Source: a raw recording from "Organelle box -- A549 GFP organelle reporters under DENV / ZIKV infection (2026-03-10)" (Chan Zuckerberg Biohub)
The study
Live A549 human lung adenocarcinoma cells, each well carrying one GFP-tagged organelle marker, were imaged in 3D every 6 hours on a spinning-disk confocal, in two uninfected wells, one Dengue-infected well and one Zika-infected well per marker.

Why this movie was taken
It is one field of many in a systematic collection, not chosen for what it shows. It comes from Dengue well C3 (16 fields with this marker); fields of one well may overlap and are not independent replicates. Left panel: GFP-tagged ACTB, a marker for the actin cytoskeleton, as a maximum projection that may not span the whole cell depth, shown with gamma 0.7 and fixed contrast; the brightest parts can saturate. Right panel: label-free phase of the same field, one plane, reconstructed from brightfield. Scale 0.353 µm per pixel. Four frames, at 0, 6, 12 and 18 h after the first; filming began a few hours after virus was added, dose not given. No channel reports which cells are infected. Cells can move, divide or detach unseen between frames. Bleaching, drift and focus are uncorrected.

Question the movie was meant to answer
Do the actin reporter and the shape, number or arrangement of cells change over 18 h in a Dengue-exposed well, and how does this compare with uninfected and Zika wells?

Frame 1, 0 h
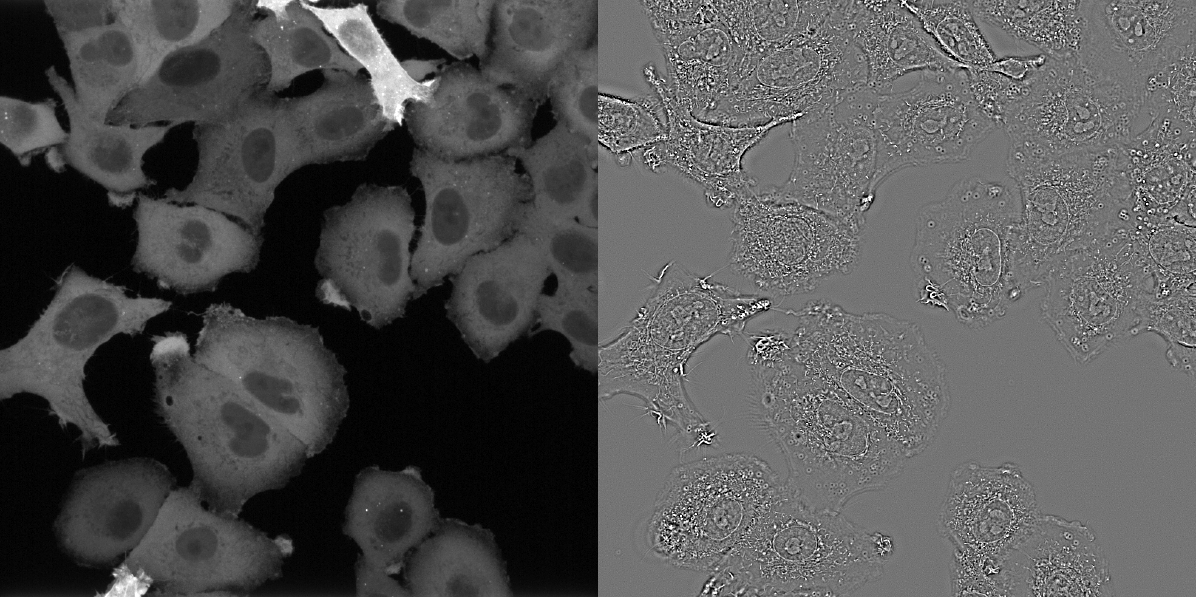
These A549 lung epithelial cells use actin to spread, hold neighbours and crawl. Monomers polymerise into branched networks that push out lamellipodia and ruffles, while bundled filaments form filopodia and contractile cables. ACTB-GFP reports both filaments and the unpolymerised pool. Dengue virus enters by endocytosis and replicates on ER-derived membranes. In another cell line, Rac1 activity fell within an hour of Dengue entry and rose by 12 to 24 h, alongside actin remodelling [PMC2930870], so the experiment asks whether exposed cells change their actin, shape or number.

A few hours after virus addition, the cells are mostly well spread, in subconfluent islands with open substrate that leaves room to migrate. ACTB-GFP fills the cytoplasm almost evenly and is lower in the nuclei, with few stress fibres visible. This suggests a large soluble pool, although projection and weak incorporation of tagged actin could hide fine filaments. Actin concentrates in small edge patches, probably ruffles or retracting tips, and short spikes fringe several margins. One narrow cell, and parts of two others cut by the field edge, are far brighter than their neighbours, through higher expression, greater thickness or contraction; they cannot be called infected. Phase shows granular cytoplasm, distinct nuclei and nucleoli, and no widespread rounding or detachment. This is a baseline for this field, not proof of an uninfected state.

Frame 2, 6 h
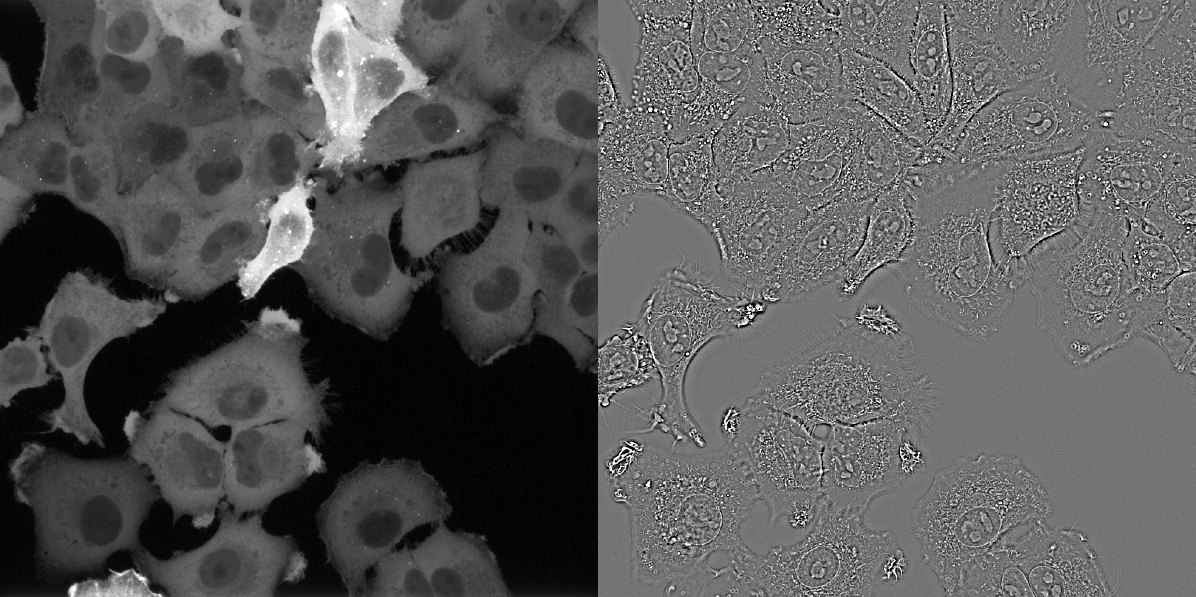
The cells are still migrating, spreading and closing ranks, with no sign of actin collapse, and one is probably dividing. Cell cover has risen from about 61% to 70% of the field. The upper island has filled most of its internal gaps and advanced its margin, through migration and perhaps division. Six-hour steps prevent secure tracking. Where the lower pair sat there are now three cells, two of them small and side by side, so a division is plausible, though a neighbour could have joined.

On the right of the island, a smooth-edged cell has no visible nucleus in either channel and has drawn back from its neighbours. Fine fibres bridge the gap around it. This is probably mitosis: the nuclear envelope has gone, the cell is pulling in, and actin-rich retraction fibres keep it tied to its former footprint, as in other epithelial cells [PMC7614879].

Each of the three lower cells carries an ACTB-rich cap on its outward edge, and phase shows folded, thick texture there, favouring ruffles over retracting tips. Facing away from shared contacts fits contact inhibition of locomotion. Spikes along the free margins could be filopodia or retraction fibres.

Very bright cells now include well-spread ones, which favours high expression over contraction alone; one narrow bright cell lies at the island margin. They may be descendants or arrivals. Without widespread rounding or loss, nothing here distinguishes a Dengue effect from normal A549 behaviour.

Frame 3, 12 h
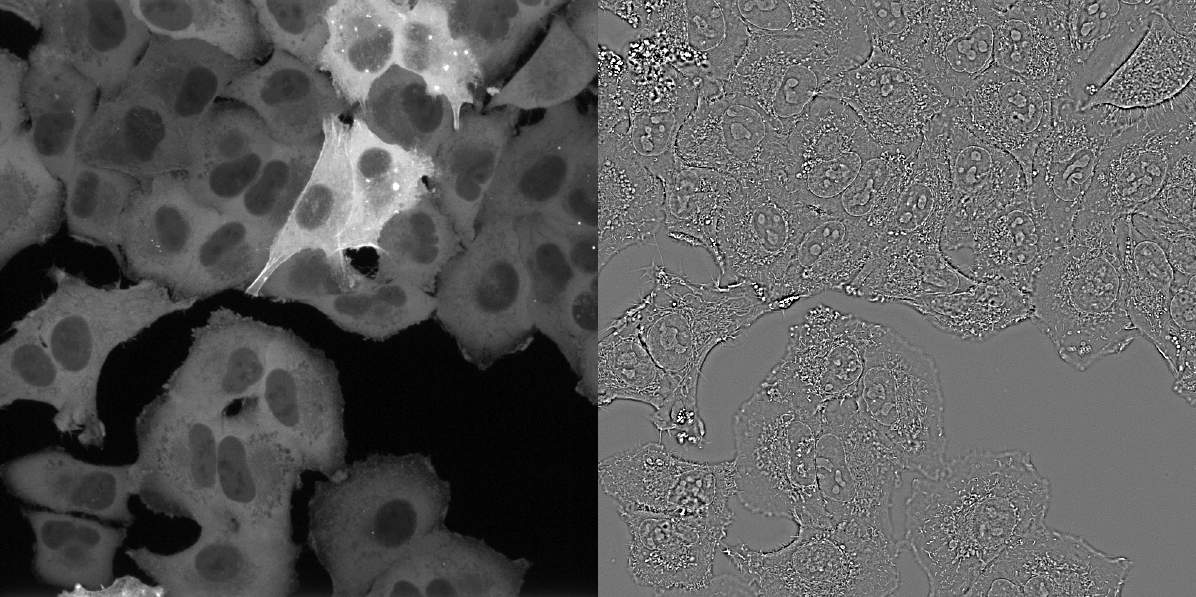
The epithelial cells keep spreading, closing gaps and probably dividing, and their actin has shifted from local ruffles to broader edges. Cell cover rises again, from about 70% to 77%. In the lower cluster the ACTB-rich caps are gone. Wide, finely serrated lamellae have replaced them, so the caps were transient. Four nuclei now lie where three did, and two small cells occupy the place of one large cell at lower left; division is likely in both, though arrivals remain possible.

The spiked gap on the right has closed around spread cells with clear nuclei, as expected if the probable mitosis there finished. Another smooth cell, at the upper right corner of the island, now lacks a visible nucleus and shows fine fibres along its drawn-in edges, so it is probably in mitosis too.

Where the narrow bright cell lay at the margin, two well-spread bright cells now adjoin, through division or a neighbour's arrival. They show straight actin bundles, a thin process reaching the island margin, and a curved cable bordering a small hole. These are probably contractile, myosin-bearing bundles pulling between adhesions. High reporter levels may make them easier to see than in dim neighbours.

A clump of refractile granules in phase at the upper left has no clear match in ACTB-GFP. It may be a vesicle-filled or dying cell, or debris. Widespread rounding or loss is absent, so no clear Dengue effect stands out.

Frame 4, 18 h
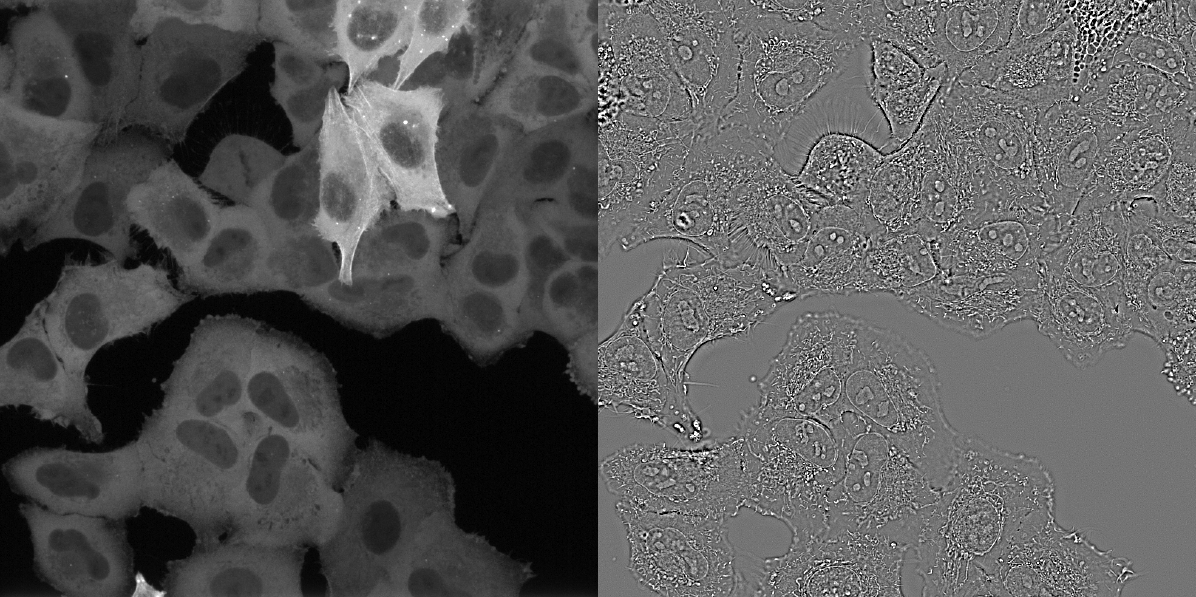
The island is still dividing and reshaping, and a gap of about 900 µm² has opened inside it, so cell cover has stopped rising (about 76%). On the gap's border a smooth, domed cell lacks a round nucleus and has a thin dark bar excluding ACTB-GFP, probably a metaphase plate seen edge-on. Fine fibres radiate from its curved edge across the gap, as expected if it pulled in during mitotic rounding and left retraction fibres anchored to the substrate. Its rounding may have helped open the gap, though neighbours could also have pulled away. Two nucleated cells now lie where the nucleus-poor cell stood at upper right, fitting a completed division.

The two bright cells have reoriented and kept their straight bundles; their process no longer reaches the island margin and the cable-edged hole has closed. The lower cluster has filled its internal hole and joined its right-hand neighbour.

A new phase pattern has appeared at the top right: a dim-reporter region is packed with compartments 1 to 2 µm across in a honeycomb, and a row of them at its tapered end matches small holes in ACTB-GFP. This is probably a cell filling with cytoplasmic vacuoles, from swollen ER, endosomes or another source. A coarser refractile patch also lies at the left edge. Vacuolation can be a flavivirus cytopathic effect; Zika makes ER-derived vacuoles in other cells [PMC6971992]. It can also be ordinary stress, and no channel shows infection here. Actin collapse or widespread loss is not evident.

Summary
A549 cells use branched actin to push out ruffles and lamellae, and bundled actin to pull and stay anchored. ACTB-GFP reports filaments plus a large soluble pool. At 0 h, spread cells formed islands around open substrate, with small ACTB-rich caps on some free edges. By 6 h, the upper island had filled many gaps, caps marked the outer edges of the lower cluster, and a probable mitotic cell on the right was ringed by retraction fibres. By 12 h, the caps had given way to broad, serrated lamellae, and a second probable mitotic cell lay at upper right. Nuclei in the lower cluster rose from two to three to four, which suggests division, though arrivals are possible. Two highly expressing cells showed straight bundles at 12 and 18 h. By 18 h, the lower cluster had joined its right-hand neighbour, a gap had opened beside a probable metaphase cell, and a honeycomb of probable vacuoles had appeared at the top right.

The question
This movie answers the question partly. Cell cover rises from about 61% to 70%, 77% and 76%; islands merge, cells probably divide, and edge caps give way to smoother lamellae. No frame shows actin collapse, widespread rounding or mass loss. Most of this is not Dengue-specific: in one field from each of two uninfected wells and one Zika field, cover also rose, and caps and bright puncta were present. The possible exception is vacuolation. Another field of this Dengue well contains clearly vacuolated cells with intact nuclei at 18 h, as well as blebbing, probably dying cells. The two uninfected fields show no such honeycomb, nor does the Zika field. These are few fields, from one Dengue well, without infection status or a pre-virus frame, so vacuolation is a candidate Dengue effect, not an established one.

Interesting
1. Actin caps are common at 0 and 6 h but scarce later. They could be ruffles, perhaps with macropinocytosis, that subside as cells spread and make contacts, or a response to medium change. They also occur in both uninfected fields, fading in one and persisting on a few cells in the other, so Dengue is not needed to explain them. Test with more time-matched mock fields, dextran uptake and minute-scale imaging.

2. Probable mitotic cells border fibre-spanned gaps at 6, 12 and 18 h. Rounding may briefly open the epithelial sheet, while retraction fibres preserve anchorage and guide respreading [PMC7614879]. An uninfected field shows the same fibres around a metaphase cell. Mitosis is likely, but causing the gaps is uncertain. Test with a DNA marker, frequent imaging and mitotic inhibitors.

3. The honeycomb at 18 h may be late vacuolation. Zika causes ER-derived vacuoles and paraptosis-like death in other cells [PMC6971992], and Dengue exposure vacuolates monocytic phagocytes [PMC8121593]; whether this happens here is a guess. Test with an ER marker, Dengue antigen staining and vacuole counts across all wells.

4. ACTB-GFP puncta are clearest in the brightest cells from 6 h, but occur in some dim cells at 0 h and in uninfected fields. They could be actin-coated vesicles, reporter aggregates or lysosomal GFP. Overexpression alone does not explain them. Test with phalloidin and LAMP1 staining.

